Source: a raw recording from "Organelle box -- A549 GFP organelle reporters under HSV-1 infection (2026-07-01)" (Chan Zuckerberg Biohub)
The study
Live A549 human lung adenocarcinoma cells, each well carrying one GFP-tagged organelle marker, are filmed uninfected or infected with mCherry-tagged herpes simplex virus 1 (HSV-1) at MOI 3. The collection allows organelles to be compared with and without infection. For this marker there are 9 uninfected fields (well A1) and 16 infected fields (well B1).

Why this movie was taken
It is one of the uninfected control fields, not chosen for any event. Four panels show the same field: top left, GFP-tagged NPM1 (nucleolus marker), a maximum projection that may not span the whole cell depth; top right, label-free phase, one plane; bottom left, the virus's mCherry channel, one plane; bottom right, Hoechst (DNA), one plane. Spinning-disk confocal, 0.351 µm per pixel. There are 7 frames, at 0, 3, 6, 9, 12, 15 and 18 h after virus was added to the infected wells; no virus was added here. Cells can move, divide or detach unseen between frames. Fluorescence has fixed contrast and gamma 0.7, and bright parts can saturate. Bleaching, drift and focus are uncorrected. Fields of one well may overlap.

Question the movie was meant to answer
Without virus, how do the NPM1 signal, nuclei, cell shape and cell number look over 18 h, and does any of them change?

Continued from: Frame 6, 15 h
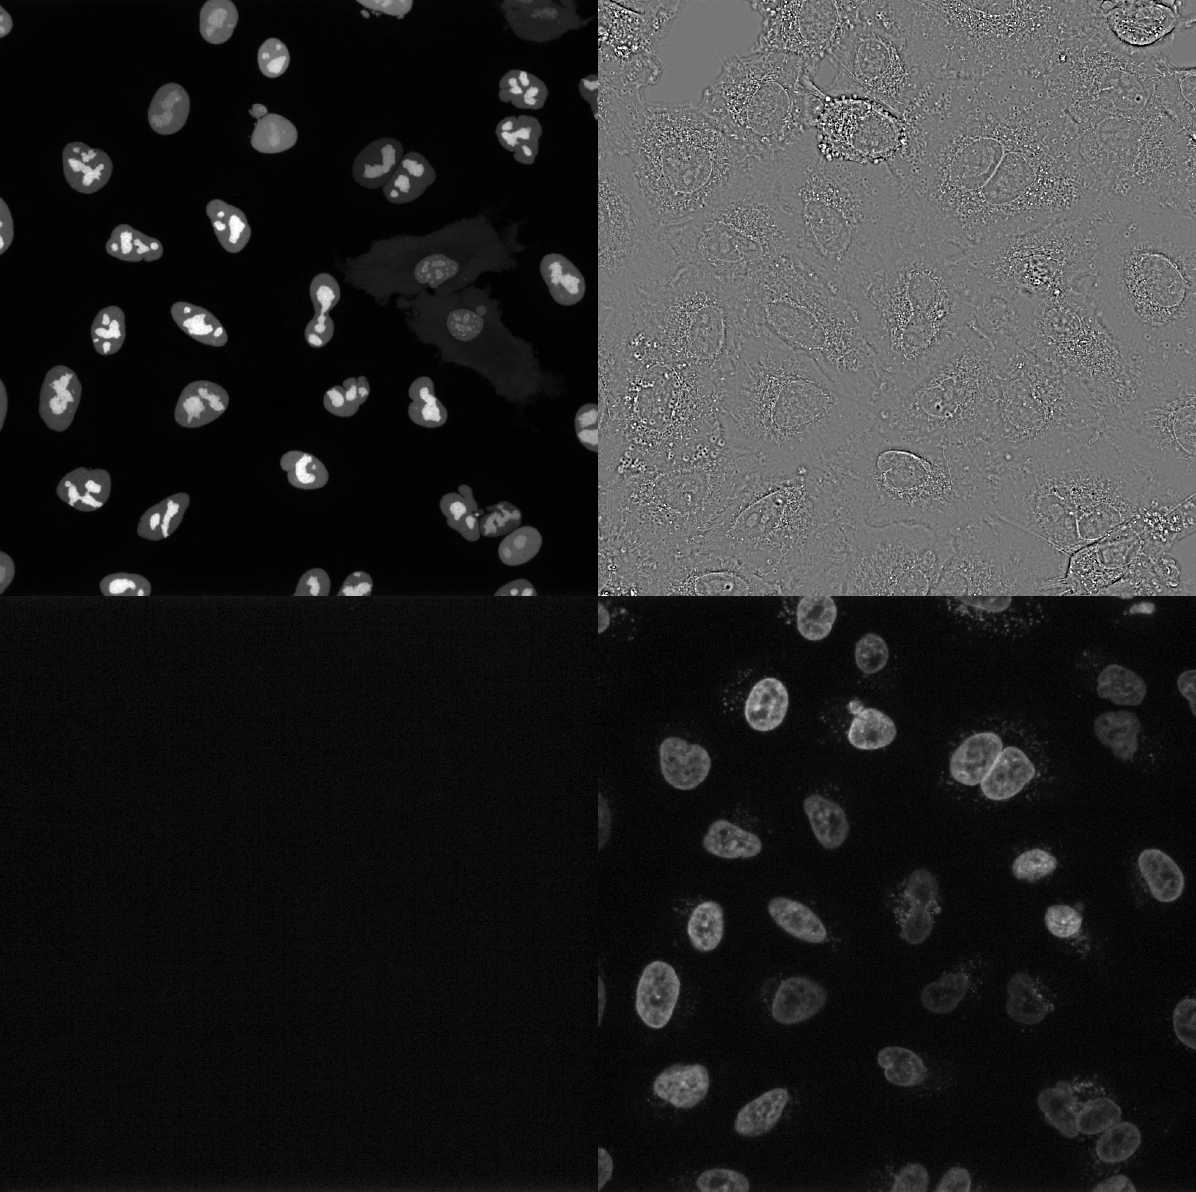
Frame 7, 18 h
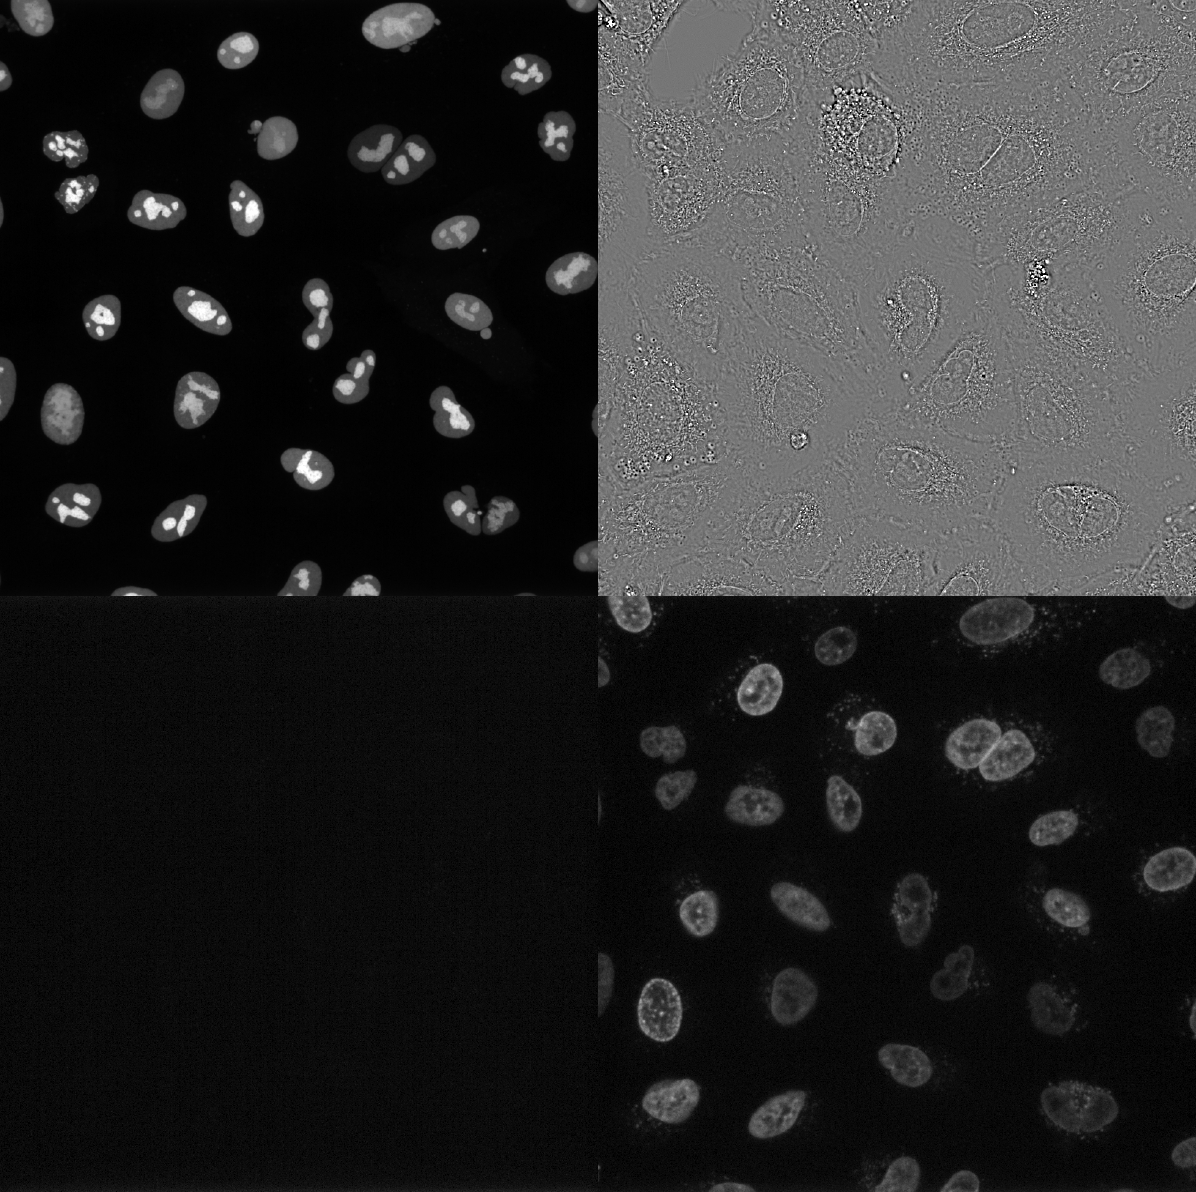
The cells keep cycling to the end. The pair right of the dumbbell has cleared about nine-tenths of its cytoplasmic NPM1 signal, by import into larger nuclei plus some thinning as the cells spread, and small foci have given way to a few bodies, supporting early G1 at 15 h. Both daughters keep their parent's weak nucleolar contrast. The small body by the lower nucleus persists with NPM1 and faint Hoechst, strengthening the micronucleus reading.

On the left, one nucleus has been replaced by two small, irregular ones with fragmented NPM1 bodies, probably new daughters. Below them, a nucleus has lost most nucleolar contrast while its Hoechst became clumped and rimmed, probably prophase: NPM1 is dispersing as chromatin condenses. The dividing cell at the upper-right edge has left view or can no longer be identified.

The dumbbell's strand has pulled away from the upper body, but a separate NPM1 rod still fills the neck, so the link has broken at one end without emptying the constriction or dividing the nucleus. The spindle cell has probably left the multilobed nuclei, which lie pressed into one oval contour within a flat cytoplasm, consistent with one multinucleate cell.

mCherry remains absent. Over 18 h, division, migration and pre-existing nuclear defects changed nucleoli without virus, with no widespread NPM1 loss.

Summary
A549 cells concentrate NPM1 in nucleoli, where, from other work, it helps build ribosomal subunits on a scaffold whose molecules exchange within seconds (PMC3595268). Through 6 h the cells crawled, and some contracted and re-spread, while nucleoli changed shape but mostly stayed assembled.

Mitosis then showed that this structure is rebuilt each cycle. At 9 h a rounded cell had dispersed its NPM1, and probable daughters nearby held small foci and faint cytoplasmic NPM1. By 12 h the rounded cell's probable daughters already had compact nucleoli. At 15 h a probable late anaphase or telophase cell lay at the upper-right edge, with NPM1 brighter over both chromosome masses, and two early-G1 cells beside the dumbbell nucleus still held much cytoplasmic NPM1. By 18 h these two had lost about nine-tenths of that signal and carried fewer, larger bodies, consistent with import and fusion. New daughters and a probable prophase appeared on the left. Paired, multilobed and micronucleated nuclei were present throughout, pointing to chromosome-segregation or cytokinesis errors that preceded the movie, although the upper-right pair was probably two cells, since only one of its nuclei divided.

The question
The movie answers it partly. NPM1 stayed nucleolar in most interphase cells at every time point: median contrast between nucleolus and nucleoplasm was about 4-fold at 0 h and 3.5-fold at 18 h, whereas in one infected field it fell from about 4 to 1.3. Dispersal was mainly around mitosis (9 to 18 h). Nuclei moved, changed shape and divided, and some defects lasted from 0 to 18 h. Cells spread into open substrate, which shrank from about 28% of the field to 2%. Visible nuclei rose from roughly 24 to 35, with a peak near 38 at 15 h, through division and migration across the edges. No clear death was seen, but blebbing bodies at the left edge at 3 h were lost. mCherry stayed absent. Three-hour gaps, saturation and one field prevent measuring division rate, NPM1 amount or variability.

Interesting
1. The dumbbell nucleus lost its NPM1 strand across the neck by 6 h, when the neck was narrowest (about 3.5 µm), began refilling it by 9 h and had a thick strand at 12 h, when the neck was widest (nearly 7 µm). By 18 h the strand had broken from the upper body, but a rod still filled the neck. Constriction width may control whether nucleolar material can bridge it. The shape changes are clear, the mechanism only probable. Minute-scale 3D imaging with photobleaching of one lobe would test exchange.

2. Two tightly paired nuclei, apparently in one cytoplasm, had NPM1 signals that converged. The brighter exceeded the dimmer about 2.8-fold in nucleoplasm at 0 h and 1.4-fold at 18 h, by dimming while the other held steady; their Hoechst stayed nearly equal. Old NPM1 may be lost while newly made protein is shared, as after a cell fusion or unequal inheritance; that is a guess. A membrane marker and photoconvertible NPM1 would test it.

3. The upper-left cell with outlying DNA bodies survived 18 h with diffuse nuclear NPM1 and little nucleolar contrast. It is the extreme of a weak-contrast minority, one of which divided and passed weak contrast to both daughters, so in that cell it did not block cycling. Its nucleolar signal is itself low, so a bright nucleoplasm alone does not explain it; chronic nucleolar stress or altered expression could. Staining for fibrillarin, p53 and nascent rRNA would distinguish them. Such cells could mimic a viral effect.

